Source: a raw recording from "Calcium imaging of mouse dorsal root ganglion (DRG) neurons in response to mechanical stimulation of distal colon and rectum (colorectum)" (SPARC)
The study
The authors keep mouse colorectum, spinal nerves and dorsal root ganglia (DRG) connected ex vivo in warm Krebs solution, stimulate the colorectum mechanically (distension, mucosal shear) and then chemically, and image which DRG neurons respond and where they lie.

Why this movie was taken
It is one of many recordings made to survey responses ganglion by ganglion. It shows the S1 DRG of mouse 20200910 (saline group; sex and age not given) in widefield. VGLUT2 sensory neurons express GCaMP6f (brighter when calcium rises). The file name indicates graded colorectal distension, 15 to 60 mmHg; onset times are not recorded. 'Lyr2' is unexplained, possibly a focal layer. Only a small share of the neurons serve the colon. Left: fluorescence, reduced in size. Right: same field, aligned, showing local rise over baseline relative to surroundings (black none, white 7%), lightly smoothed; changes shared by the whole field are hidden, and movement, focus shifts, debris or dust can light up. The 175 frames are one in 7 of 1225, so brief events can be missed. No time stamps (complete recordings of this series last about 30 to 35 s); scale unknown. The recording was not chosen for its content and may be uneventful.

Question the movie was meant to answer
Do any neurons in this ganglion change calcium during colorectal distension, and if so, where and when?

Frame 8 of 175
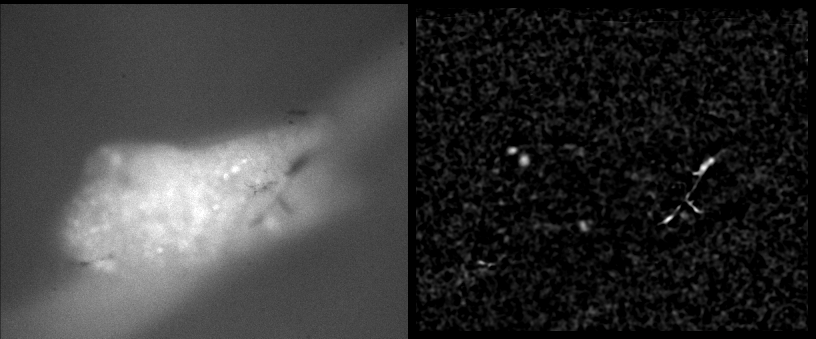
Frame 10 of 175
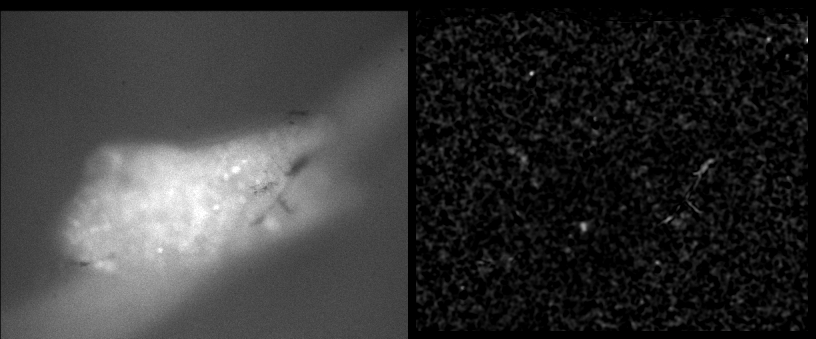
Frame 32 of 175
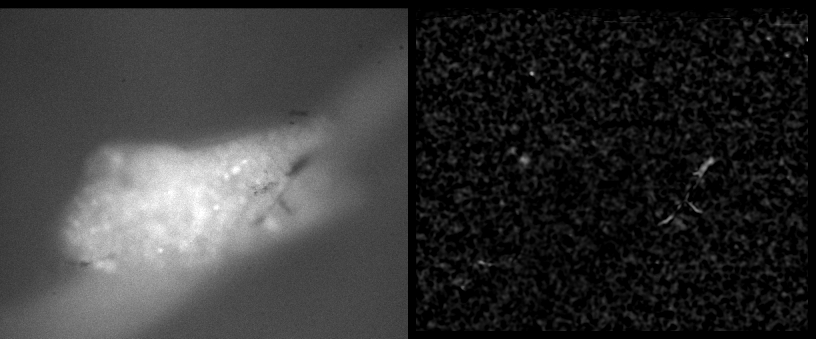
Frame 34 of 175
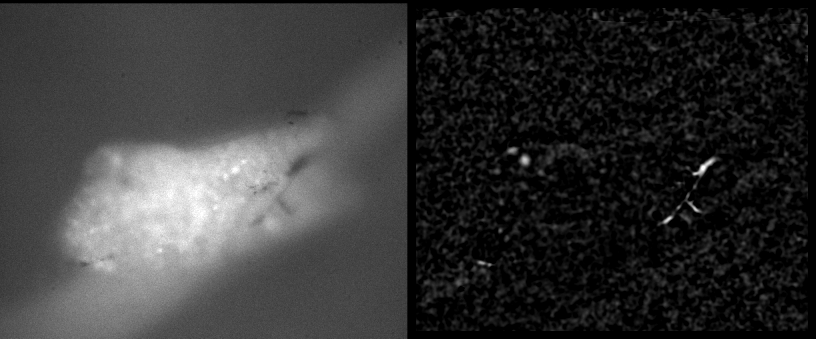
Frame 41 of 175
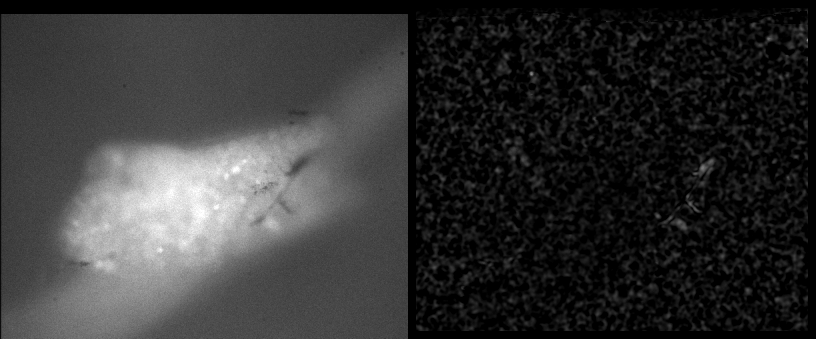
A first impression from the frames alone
One neuron gives two separate calcium transients that are not step-onset responses. Seen: a compact soma-sized signal is present at frames 5, 8 and 10 and gone by 15. It reappears faintly at 125, is clear at 130 and 132, and is almost gone at 135. Both events fall on almost the same spot in the aligned field although the tissue was displaced very differently. The first begins at rest and outlasts the first pull; the second begins during the fourth hold and outlasts most of the release. Established: spikes reaching a DRG soma open calcium channels and brighten GCaMP6f, and muscular colorectal afferents should fire as stretch begins. Inference: this is real somatic calcium in one neuron, silent at the second, third and fourth onsets, so a spontaneous burst or input from another tissue fits better than distension coding.

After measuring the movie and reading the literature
One sensory neuron flickers twice, ignoring colon stretch
In a mouse sensory ganglion recorded while the colon was stretched in four steps, one cell-sized spot brightened by 3-4% for about two seconds, twice, at times that followed neither the tissue movement nor three of the four stretch onsets; the likeliest cause, which could not be tested here, is a nerve cell firing on its own.

Primary sensory neurons that brighten in a GCaMP6f recording need not be answering the stimulus. This S1 ganglion was displaced in four growing steps, fitting the 15-60 mmHg series. One soma-sized spot brightened twice.

What could not be tested comes first. There is no pressure trace, unstimulated control, tracer or nerve block, so cause and target tissue are inference.

The events themselves are well supported. The spot stays within a pixel in the tissue while the ganglion moves up to 24. It reached 4.0% at frame 9 and 3.0% at frame 131 against noise of 0.6%, about 6 SD after displacement and drift were regressed out. The two residual images coincide (r=0.90). Frames in the same tissue state lack it. In a search not tuned to it, 1 of 183 sites had two events above 1.5%, and it was this one.

Could processing have made it? The spot is present in the less processed fluorescence panel, with and without my realignment, so the enhanced panel did not create it. Keeping one frame in seven and aligning rigidly could hide separate spikes and blur onsets, and local tissue deformation is not fully excluded: movement-locked spots as large occur in L2.

Timing does not follow pressure in a simple way. Event 1 was rising before the first pull, probably already from frame 1. Event 2 starts late in hold 4 and outlasts most of the release. Three of three later onsets gave no rise. Against independence: the first onset is masked, release 1 gave +0.93% in scattered frames, and both starts precede a transition by six frames or fewer, expected by chance about 12% of the time. Smaller brightenings, such as frame 154, remain undecided.

With published 5-s steps as the clock, each event lasts about 2 s, against 1.31 s for one spike. One to a few spikes suffice.

The likeliest reading is low-rate spontaneous firing or input from tissue other than the distended colon. Tracing found 68 of 2060 such neurons to be colorectal, so unrelated cells should dominate. Colon contraction or contact remains possible.

None of five other movies showed a convincing movement-independent pair; in the sister recording this region is out of focus. The method paper discusses evoked activity only in the passages read. Spontaneous transients in a few per cent of DRG neurons are established, most closely by PMC6625980. This is one ordinary example: one cell, two events.

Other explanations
1. Colon-driven activity that is not step-locked, such as contraction, mucosal contact or fluid movement (about 14%). For: colon attached; both events overlap a displacement transition; +0.93% at release 1. Against: 0 of 3 later onsets and no clear rise at releases 2-3; only 3.3% of VGLUT2-lineage lumbosacral neurons were colorectal by tracing (68 of 2060).

2. Movement, focus or registration artefact (about 8%). For: large displacement; the spot lies at the end of an edge that lights up at rest; other movies do contain movement-locked spots this large (L2 up to 3.4%). Against: absent in state-matched frames; about 6 SD after regression; same result with and without local realignment.

3. Response to the first step only (about 3%). For: a dip at frame 7, then the maximum at frames 8-9. Against: the rise began earlier; no published class responds at 15 but not at 30-60 mmHg.

4. Dust or debris (about 2%). Against: fixed in tissue to 1 px and back at the same place about 115 frames later.

5. Non-neuronal calcium (about 1%). Against: VGLUT2-Cre expression; not tested here.

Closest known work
Nearest: PMC6625980 (opened). Spontaneous Ca transients in 14.1% of mouse DRG neurons awake and 4.3% under anaesthesia (GCaMP6s, two-photon, 5.8 s in awake mice); cites about 3% in vitro. Same: unprompted transients in DRG neurons. Differs: in vivo L4, Thy1 line, no colon attached. What is left as new is only one further example, in an S1 ganglion with colon attached.

PMC11017743 (opened): spontaneous DRG activity by GCaMP6s in inflammatory pain, in vivo.

PMC6513768 (opened): same kind of preparation, including S1; 791 responding colorectal neurons; evoked responses only in the passages read.

PMC7991386 (opened): method paper; evoked classes and single-spike kinetics.

PMC6288476 (opened): review; mucosal colorectal afferents are generally silent at rest and insensitive to distension.

PMC6529466 (opened): from its abstract, injury-linked spontaneous activity in rats; no matching control figure was found.

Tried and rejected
A detector that removed the five main movie components missed this spot, though it recovered an injected 5% spot (labelled 3% in the printout) at z 9.4. Removed components can absorb a recurrent signal (inference), so I used state-matched subtraction, which recovered an injected 3% spot at z 7.5 and ranked the real spot first. That z of 6.1 is not extreme across movies: single sites reach 6.0 (Lyr1), 6.6 (L2), 6.6 (L1 shear) and up to 9.3 in 20200123 S1, where many sites change together. Single-event scores are also not unique: 2.72% here, 2.41% in Lyr1, 2.13% in L5, 3.50% in L2; the four top candidates plotted included three from other movies that followed the steps or were noise. A single-frame search ranked the spot fifth (z 5.1). The chance of both starts lying within 6 frames before a transition was first guessed at about 7% and is about 12% when computed. Registration checks failed on a library argument.

